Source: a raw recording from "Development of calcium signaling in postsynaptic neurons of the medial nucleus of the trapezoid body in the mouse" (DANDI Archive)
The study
The authors image calcium in neurons of the medial nucleus of the trapezoid body (MNTB), an auditory brainstem relay whose neurons are each driven by a giant glutamatergic synapse, the calyx of Held. Slices come from mice aged one day to three weeks, spanning hearing onset at about day 12, and receive transmitter receptor agonists or trains of electrical stimuli.

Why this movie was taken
It is the 100 Hz stimulation recording from a male mouse at postnatal day 21; the session also has 10 and 50 Hz movies. Widefield GCaMP fluorescence (brighter when calcium rises). Left: fluorescence at fixed contrast, not corrected for bleaching. Right: brief dF/F changes against each pixel's running 40 s median after linear detrending, black -0.8% to white +2.5%, so slow or sustained changes are suppressed. There, paired light and dark edges suggest tissue movement, and horizontal bands or uniform shifts may be optical. No motion correction. 97 frames, about 2 s apart, 0 to 192.1 s; every second raw frame of 31-223 of 240, binned 4x4. Stimulus times and spatial scale are not recorded; orientation may be rotated or mirrored.

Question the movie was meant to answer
Does calcium in MNTB neurons change with 100 Hz stimulation at this age, and if so, in which cells and when?

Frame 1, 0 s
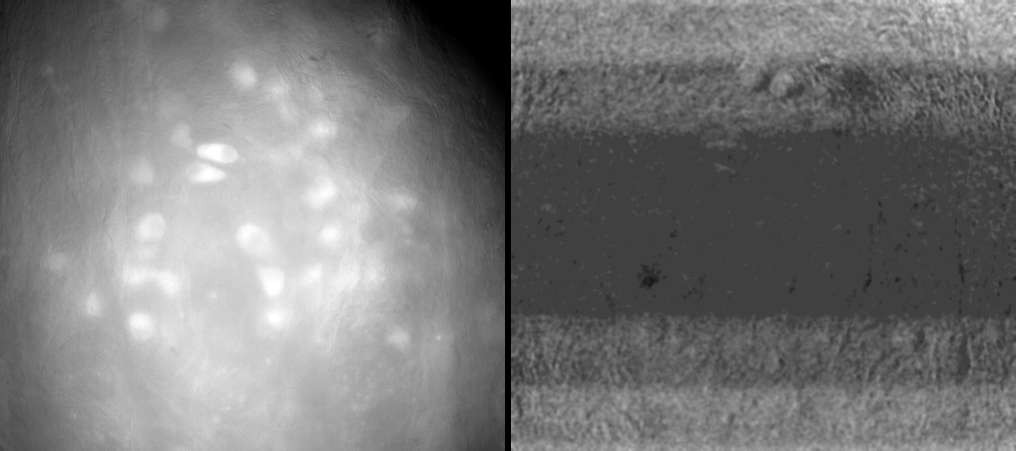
The tissue is a brainstem slice containing MNTB principal neurons, with roughly two dozen rounded GCaMP-positive cell bodies standing out from a hazy background of out-of-focus cells and neuropil. The streaks running between them are probably fibre bundles.

In the intact animal, a globular bushy cell in the opposite cochlear nucleus drives each principal neuron through a calyx of Held. The neuron relays those spikes as precisely timed glycinergic inhibition to other auditory nuclei. At P21, after hearing onset, work elsewhere shows fast AMPA currents, reduced NMDA currents, and strong potassium currents that keep spikes brief. Calcium entering through voltage-gated channels and glutamate receptors is buffered and extruded, so a 100 Hz train tests whether entry can outpace clearance. A weak response could mean tight calcium control, but also cut axons or ineffective stimulation.

For now the neurons show only baseline fluorescence. Two adjacent somata are brightest, but one frame cannot separate higher resting calcium from more GCaMP, a shallower position or poor health. No soma shows a convincing brief rise: the dF/F bands cross cells and neuropil alike, so they look optical, and the small light-dark feature near the upper cells suggests tissue movement.

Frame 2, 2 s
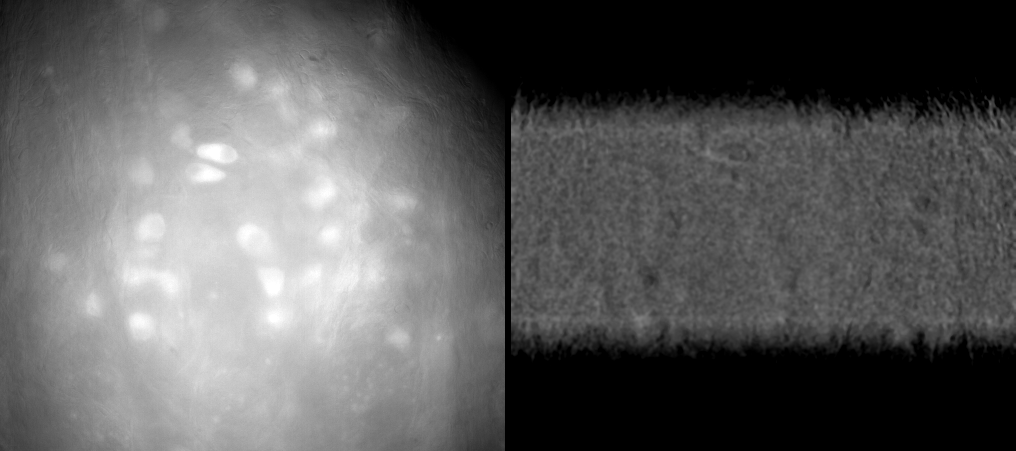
The principal neurons remain at baseline: no soma brightens between 0 and 2 s, and the cells keep the same relative brightness in the fluorescence view. The large dF/F change follows horizontal bands that cut through somata, neuropil and cell-free tissue alike, so it is probably uneven illumination or readout. A calcium response should respect cell outlines, because each calyx drives a single neuron.

One small spot in the lower-left group sits slightly below its own median in both frames. It lies on a soma that is plainly bright in the fluorescence view and keeps the same brightness over its surroundings, so the faint dip probably comes from the detrended baseline at the start of the recording and not from low calcium. The thin light-dark edge at the brightest pair fits slight tissue movement.

Without stimulus times, this quiet could be rest before a train or calcium entry too small to detect. Small responses in the outer, darkened bands would also be masked here.

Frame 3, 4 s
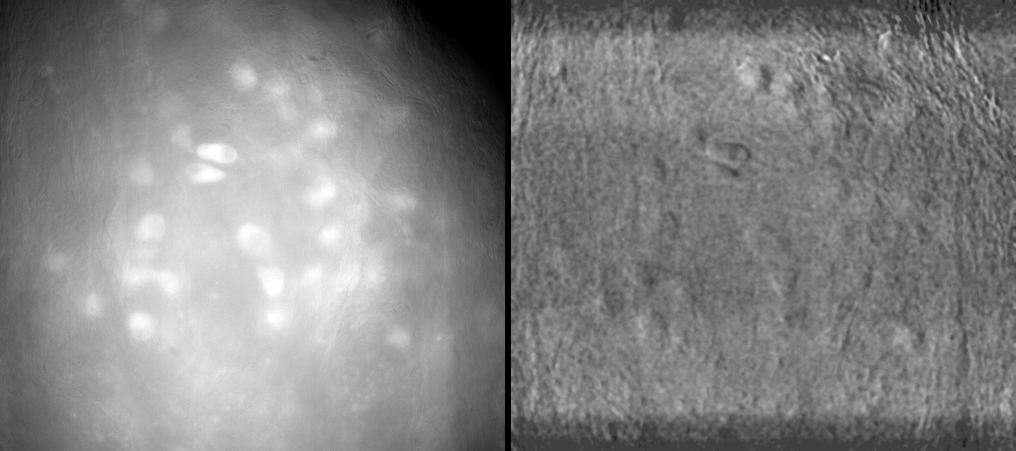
The slice has shifted slightly, and the principal neurons still give no convincing calcium response. Several somata now carry a light edge on one flank and a dark edge on the opposite one, clearest at the brightest pair and the uppermost cell. The fibre texture near the slice margin shows similar fine light-dark relief. Calcium entry should brighten a whole cell body, whereas matching edges on separate cells and on fibres point to tissue displaced together, perhaps by bath flow or slow relaxation of the slice.

The uppermost soma deserves watching because its light patch is broader than an edge, but the dark patch beside it makes displacement the simpler explanation. The lower-left soma with the faint dip is as bright against its surroundings as at 0 s, so nothing suggests that its calcium has changed.

The strong outer bands have mostly lifted, across cells and neuropil together, supporting an optical origin. The outer neurons can now be judged better, and none shows a clear rise.

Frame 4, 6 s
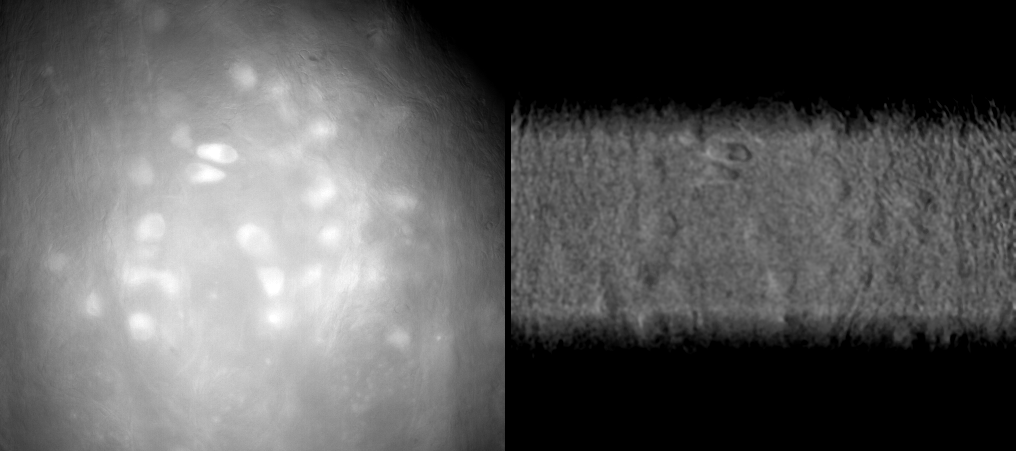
The principal neurons in the part of the nucleus that can still be judged stay at baseline, with no whole soma brightening between 4 and 6 s. The brightest pair keeps nearly the same relief, light on one flank with a dark rim opposite, and a soma lower in the nucleus keeps a faint dark crescent on the same side as that rim. The slice therefore seems to be holding its small displacement rather than springing back. A calcium transient would instead fill each cell body and then decay.

The outer tissue has dropped below its recent median by more than the display can show, somata and neuropil together along straight boundaries. Neurons do not share a calcium fall along such a line, so this is probably optical. It hides the uppermost soma, leaving its light patch at 4 s unresolved: I cannot tell whether a signal there decayed or the cell merely moved. Silence can be claimed only for the central cells.

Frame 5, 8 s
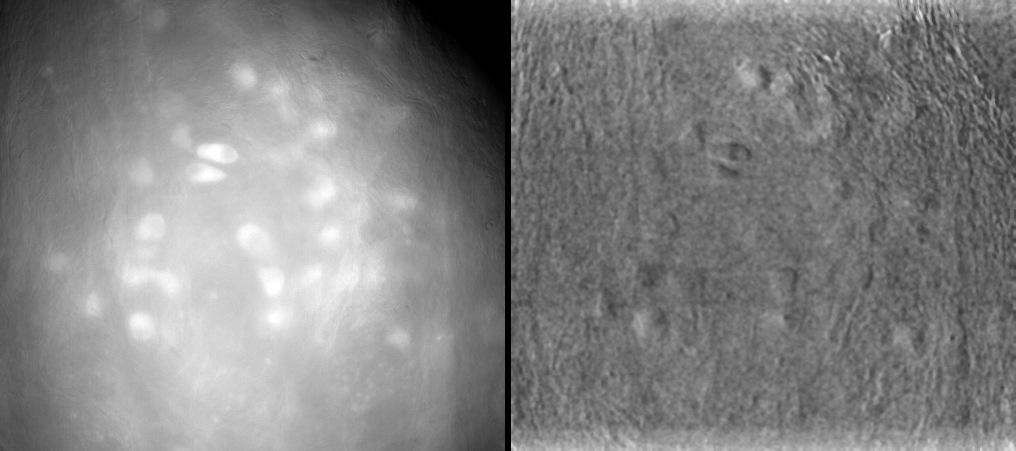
The principal neurons are still at rest across the whole field, and the slice remains displaced. With the outer tissue readable again, the uppermost soma shows the same light patch with a dark patch beside it that it had at 4 s. This mostly settles the question left open at 6 s: a brief calcium transient would probably have faded over these 4 s and would not leave a dark flank, so the cell has most likely moved.

Other somata agree. The brightest pair, a cell below it and the lower cells carry dark crescents on the same flank, some with a light patch opposite, and fibres near the slice margin show the strongest relief. One shared shift explains this better than separate calcium changes in neurons driven by separate calyces.

No soma fills uniformly, so there is no sign yet of 100 Hz input outpacing calcium clearance. A small rise inside the displaced cells could still be hidden by the edges.

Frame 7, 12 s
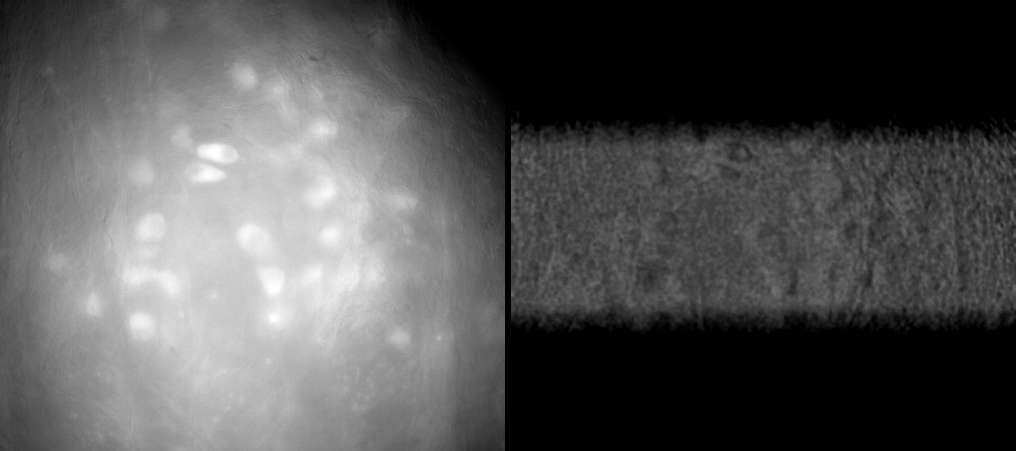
The principal neurons that can still be judged remain at baseline, with no whole soma brightening through 10 or 12 s. A train strong enough to load these cells should raise calcium within individual cell bodies. Instead, signal falls across somata, neuropil and fibres together, closing in from both outer sides along straight boundaries and slightly dimming the central strip. That pattern ignores cell outlines and so probably reflects illumination or readout rather than shared calcium extrusion.

The slice still holds its displacement: the brightest pair keeps a faint rim, and a soma lower in the nucleus keeps its one-sided dark crescent. A couple of central somata look marginally darker than their surroundings at 12 s, but this is faint and could be a small focus change, so I would not read it as falling calcium.

The uppermost cell and the lowest group are now masked, so their silence cannot be claimed here. Their steady fluorescence excludes only a large response.

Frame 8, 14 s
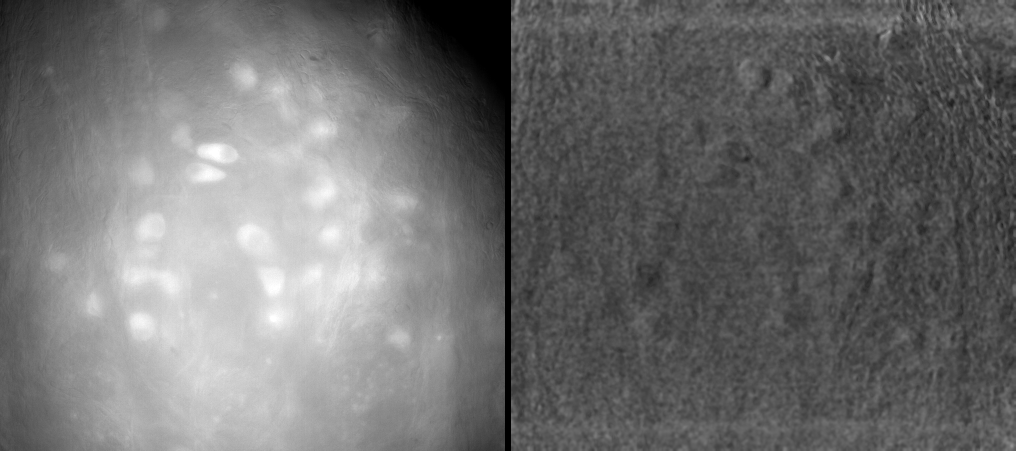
The principal neurons are still at rest at 14 s. The outer tissue has recovered across somata, neuropil and fibres within one 2 s step, far too uniformly to be calcium returning to many separately driven cells, so the uppermost and lowest neurons can be judged again. None brightens as a whole. The uppermost soma keeps its faint light patch beside a dark flank, and fibres near the slice margin keep their fine relief, so the small displacement persists.

One soma in the lower-left group still looks slightly below its median at both 12 and 14 s, as a compact patch without a clear light flank. Its fluorescence has nevertheless stayed constant relative to the tissue around it since 0 s, to within about 0.2%. The dimness is therefore a property of the detrended baseline, and there is no evidence that this cell's calcium is low or that it has moved out of focus.

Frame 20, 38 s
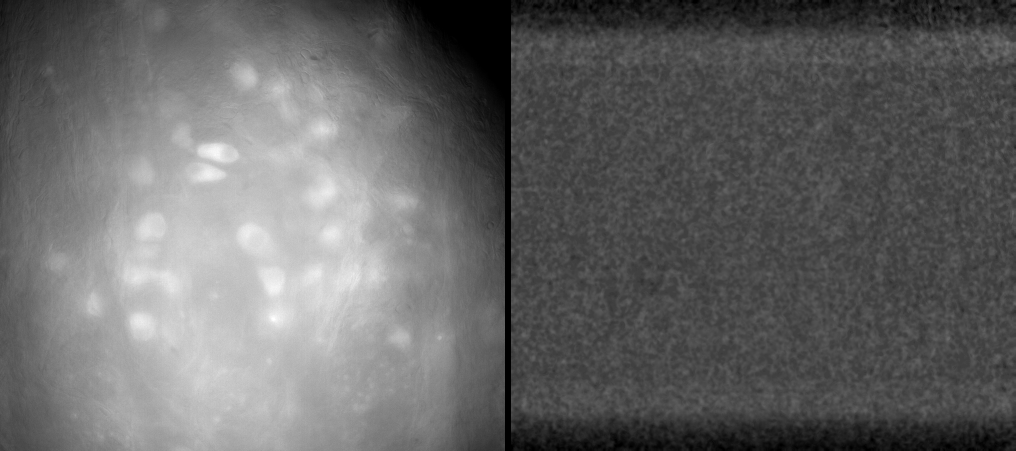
The principal neurons show no detectable calcium response between 14 and 38 s in the tissue that remains readable: no cell body fills and then decays. Their fluorescence is sliding slowly, however. Most clearly outlined somata lose about 5% of their brightness above the surrounding haze, and one in the lower-left group loses about twice that. Bleaching would do this, as would slow defocus or slowly falling calcium. A 100 Hz train that outpaced calcium clearance should lift individual somata for at least a few seconds; a small or very brief rise could still be missed.

The slice itself moves. It drifts steadily toward the fibre-rich margin until 32 to 34 s, by roughly 3% of a soma's width, and then slips partly back by 38 s. The light and dark flanks nearly vanish at 22 and 26 s because the running baseline keeps up with a steady drift, and around the uppermost soma they return on the opposite sides once it has passed its usual position. Bath flow or slow relaxation of the slice could drive this.

The lower-left soma that looked dim at 12 and 14 s loses that contrast by 22 s while its own brightness over the surroundings hardly changes, so no calcium change is needed.

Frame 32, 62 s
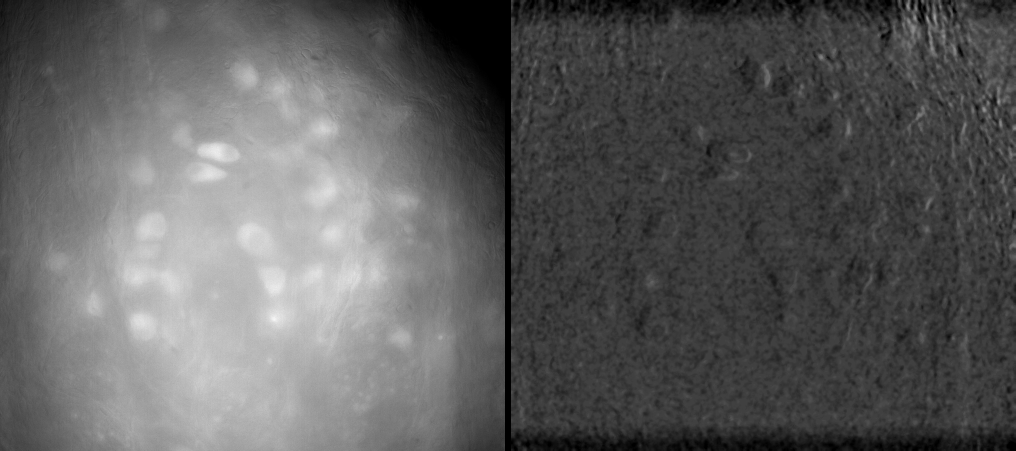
The principal neurons still give no convincing calcium response between 38 and 62 s, but the slice shifts again. It shows slight relief at 42 and 46 s, is almost still at 50 s, and has only faint edges at the brightest pair at 54 and 58 s. By 62 s many somata carry a light crescent on the flank facing the fibre-rich slice margin, several with a dark flank opposite, and the marginal fibres show the strongest relief. Cells and fibres have therefore moved together toward that margin, rather quickly after 58 s. In the brighter of the pair the light signal traces the outline instead of filling the soma, as displacement predicts.

One compact light spot at 62 s lies on the lower-left soma that looked dim at 12 and 14 s. This neuron has not become brighter: its fluorescence over the surroundings is flat from 38 to 62 s while most other somata keep fading slowly. It stands out because it fades less than the baseline expects, so this is not evidence of calcium entry.

The field-wide dip at 42 s spans cells and neuropil evenly and is probably optical.

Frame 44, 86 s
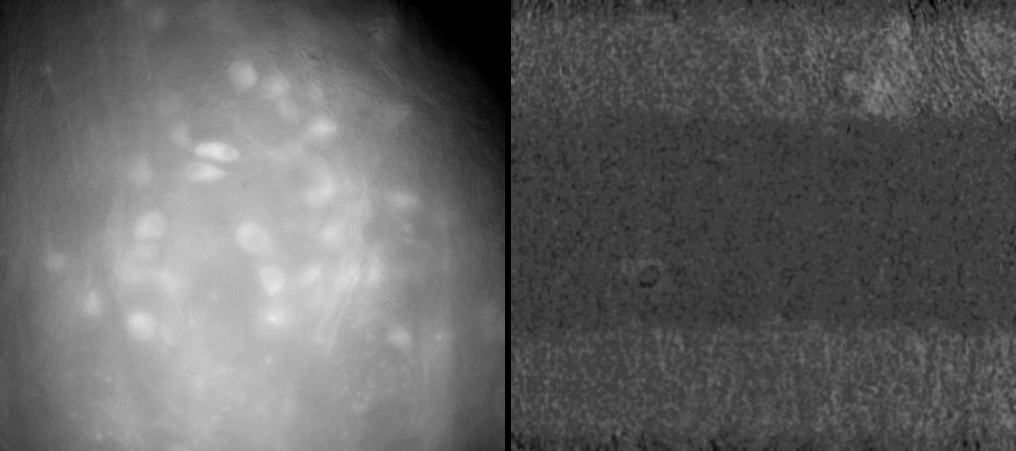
One neuron in the lower-left group is losing its fluorescence, the first cell-specific event in this slice. Its brightness above the surrounding haze is steady through 72 s, then falls to about 77% at 78 s, 59% at 82 s and 44% by 86 s, without moving. It looked light from 62 to 74 s only because its running baseline already included this fall; its fluorescence never rose. The neighbouring soma keeps its outline and other somata fade only a little, so a shift of the whole slice or a general focus change explains the loss poorly.

Falling calcium in a neuron with high resting calcium could contribute, but the speed and depth suggest that GCaMP is escaping through a failing membrane, which is my guess. Injured, GCaMP-filled neurons that take no part in evoked activity are known from neonatal cortical slices (PMC11232372). A local sinking of this one cell cannot be excluded. A broad, blurred body near the fibre-rich margin, probably a deep cell, starts to dim in the same way by 84 s.

The slice also makes its largest swing, away from that margin, between about 62 and 82 s, by roughly 6% of a soma's width. The resulting strain might have injured the neurons, but the timing alone does not show it. The other somata show shifted edges and no filling, so there is still no calcium response to 100 Hz input.

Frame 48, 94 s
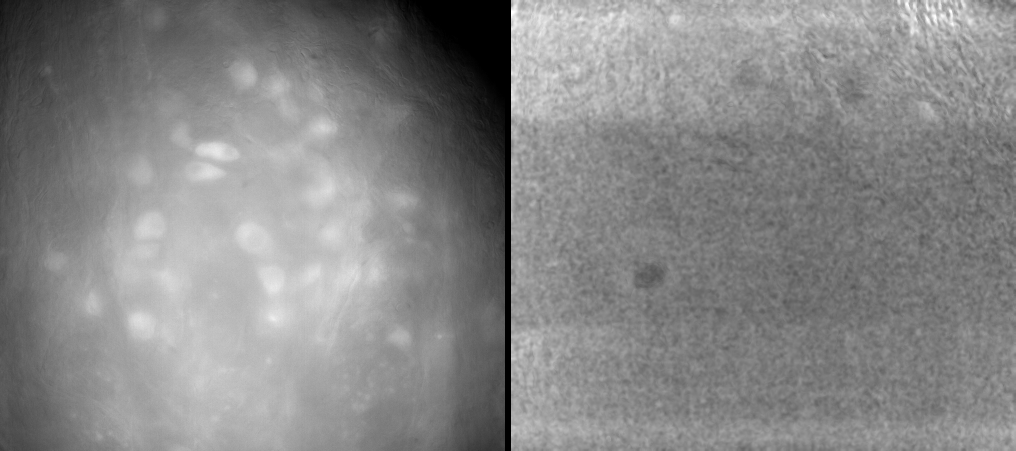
Between 86 and 94 s a faint fluorescence rise spreads through the tissue after 90 s, and it is the best candidate so far for a response to the train. By 94 s the tissue farthest from the fibre-rich margin is about 1.3% brighter than just before, against about 0.4% in the central nucleus. The brief falls at 16, 42 and 84 s were far more even, so lamp flicker alone explains this gradient poorly. In the P7 100 Hz recording of the same dataset the tissue brightens by about 10% at the matching time, so a train was probably delivered here near 90 s. Calcium entering axons, fine processes or blurred cells could give such a diffuse signal, but so could stimulus-linked tissue displacement. The slice does twitch at 92 s, when the brightest pair carries thin dark edges that largely vanish by 94 s.

No clearly outlined soma rises above its surroundings, so the postsynaptic cell bodies themselves give no detectable response.

The failing neuron in the lower-left group keeps losing fluorescence, from about 44% to 24% of its earlier brightness above the haze, and the deep body near the fibre-rich margin has lost about half. Both began before the rise, so the train did not start them.

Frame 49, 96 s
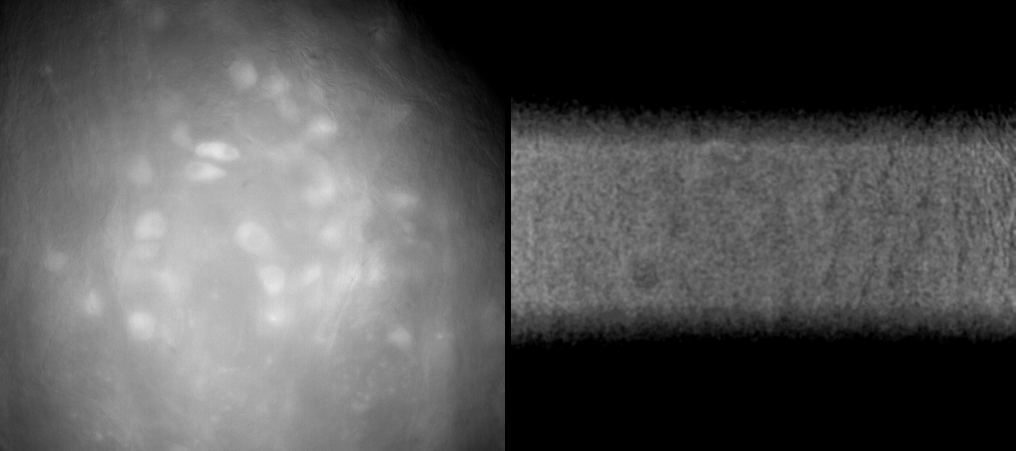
The principal neurons in the central strip stay at baseline between 94 and 96 s, with no soma filling as a whole, so there is still no sign in the cell bodies of 100 Hz input outpacing calcium clearance. The diffuse rise has passed its peak: readable tissue on the side away from the fibre-rich margin falls back by about 0.4% in this step, although it stays brighter relative to the centre than before 90 s. A decaying diffuse calcium signal would fit, as would tissue that has not returned to its place.

The failing neuron in the lower-left group does not recover. Its dark dF/F patch looks fainter here, but its brightness above the surroundings is still only about a quarter of the earlier level, so its calcium is not returning toward baseline. The brightest pair changes from thin dark edges to a faint light rim, a small shift of the slice.

The outer tissue drops again across cells and neuropil together, which is probably optical. It hides the uppermost soma, so its faint dimming at 94 s cannot be followed, and silence can be claimed only for the central cells.

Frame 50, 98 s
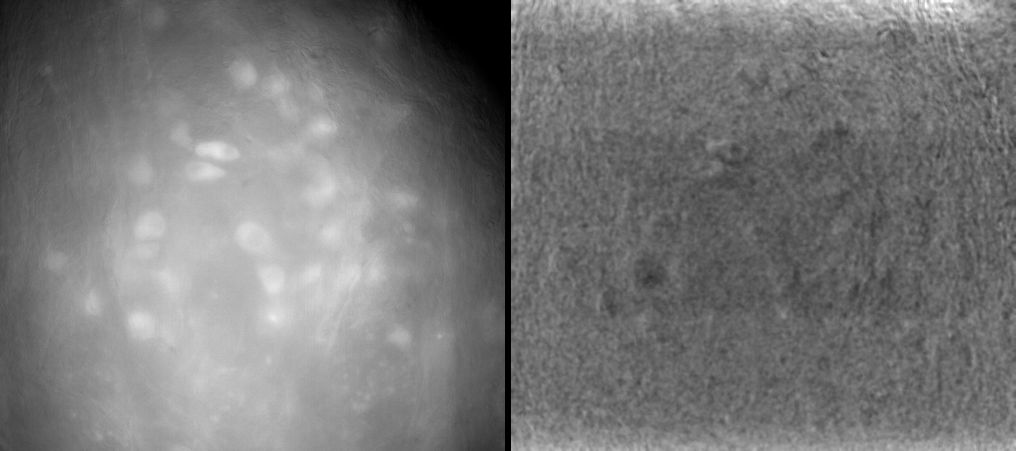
The principal neurons remain at rest between 96 and 98 s, and the slice moves slightly again. Each cell of the brightest pair now carries light patches beside dark ones instead of filling as a whole, and fibres near the slice margin show fine relief, so displacement explains these changes better than calcium entry.

The failing neuron in the lower-left group dims further, to under a fifth of its earlier brightness above the haze. The loss has been one-way through every step since it began, and the apparent flicker of its dark patch between frames reflects the changing baseline. A cell moving repeatedly in and out of focus would have brightened again, so loss of GCaMP from a damaged neuron remains the better guess. The soma beside it keeps its outline.

The outer tissue recovers across cells and neuropil together, probably optically. The uppermost soma is readable again and shows faint, uneven dark patches but no rise.

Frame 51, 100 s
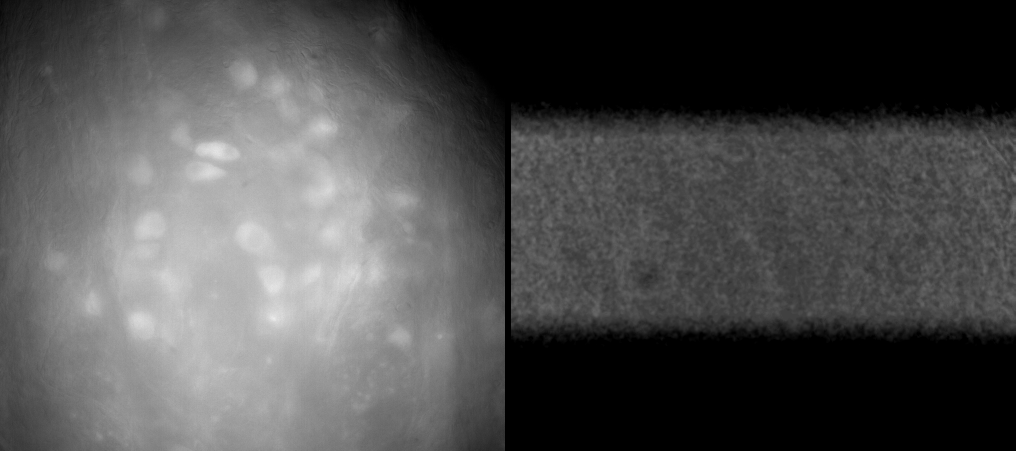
The principal neurons that remain readable stay at baseline between 98 and 100 s, and no soma fills as 100 Hz calcium loading would predict. The light and dark patches at the brightest pair have almost vanished, so the slice has probably settled for the moment; no calcium decay is needed to explain it. The diffuse brightening that peaked at 94 s continues to fade on the side away from the fibre-rich margin.

The failing neuron in the lower-left group now barely rises above the haze, at about 16% of its earlier level. Its decline is slowing, as expected when little indicator is left to lose.

The outer tissue falls across cells and neuropil together, probably optically, hiding the uppermost and lowest neurons, so their silence cannot be claimed.

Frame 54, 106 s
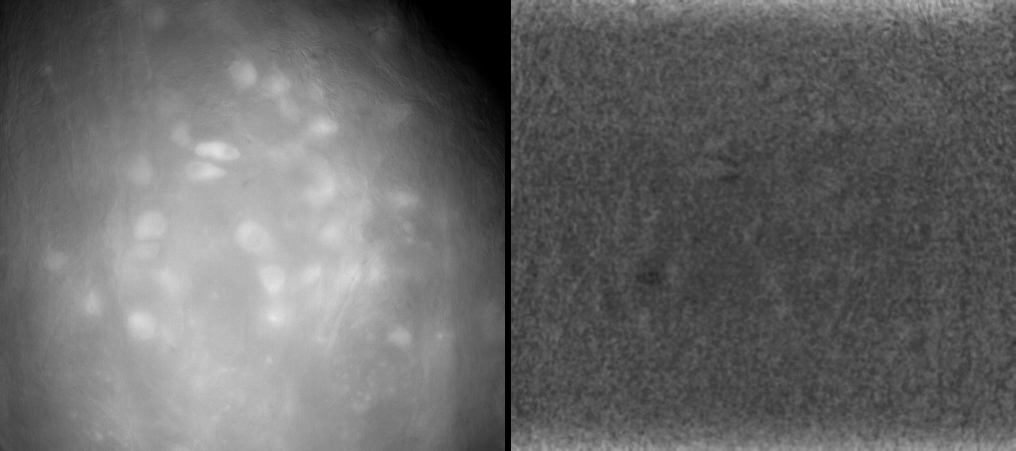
The principal neurons remain without a somatic calcium response from 100 to 106 s. The uppermost and lowest cells become readable again by 102 s, and none brightens as a whole. The diffuse rise is over: by 102 s the tissue away from the fibre-rich margin is back to its level of about 80 to 90 s. It still exceeds the centre by more than it did then, however, so some lasting displacement or slow signal may remain.

The slice shifts slightly: marginal fibres show fine relief at 102 s that fades by 106 s, while the brightest pair carries light edges and then a dark flank.

The failing neuron in the lower-left group falls to about an eighth of its earlier brightness above the haze. It stays dark against its running median because that median still remembers the brighter cell. The deep body near the fibre-rich margin keeps fading too, to about a third. Neither shows any recovery, which argues against a calcium dip that pumps or buffers would later reverse.

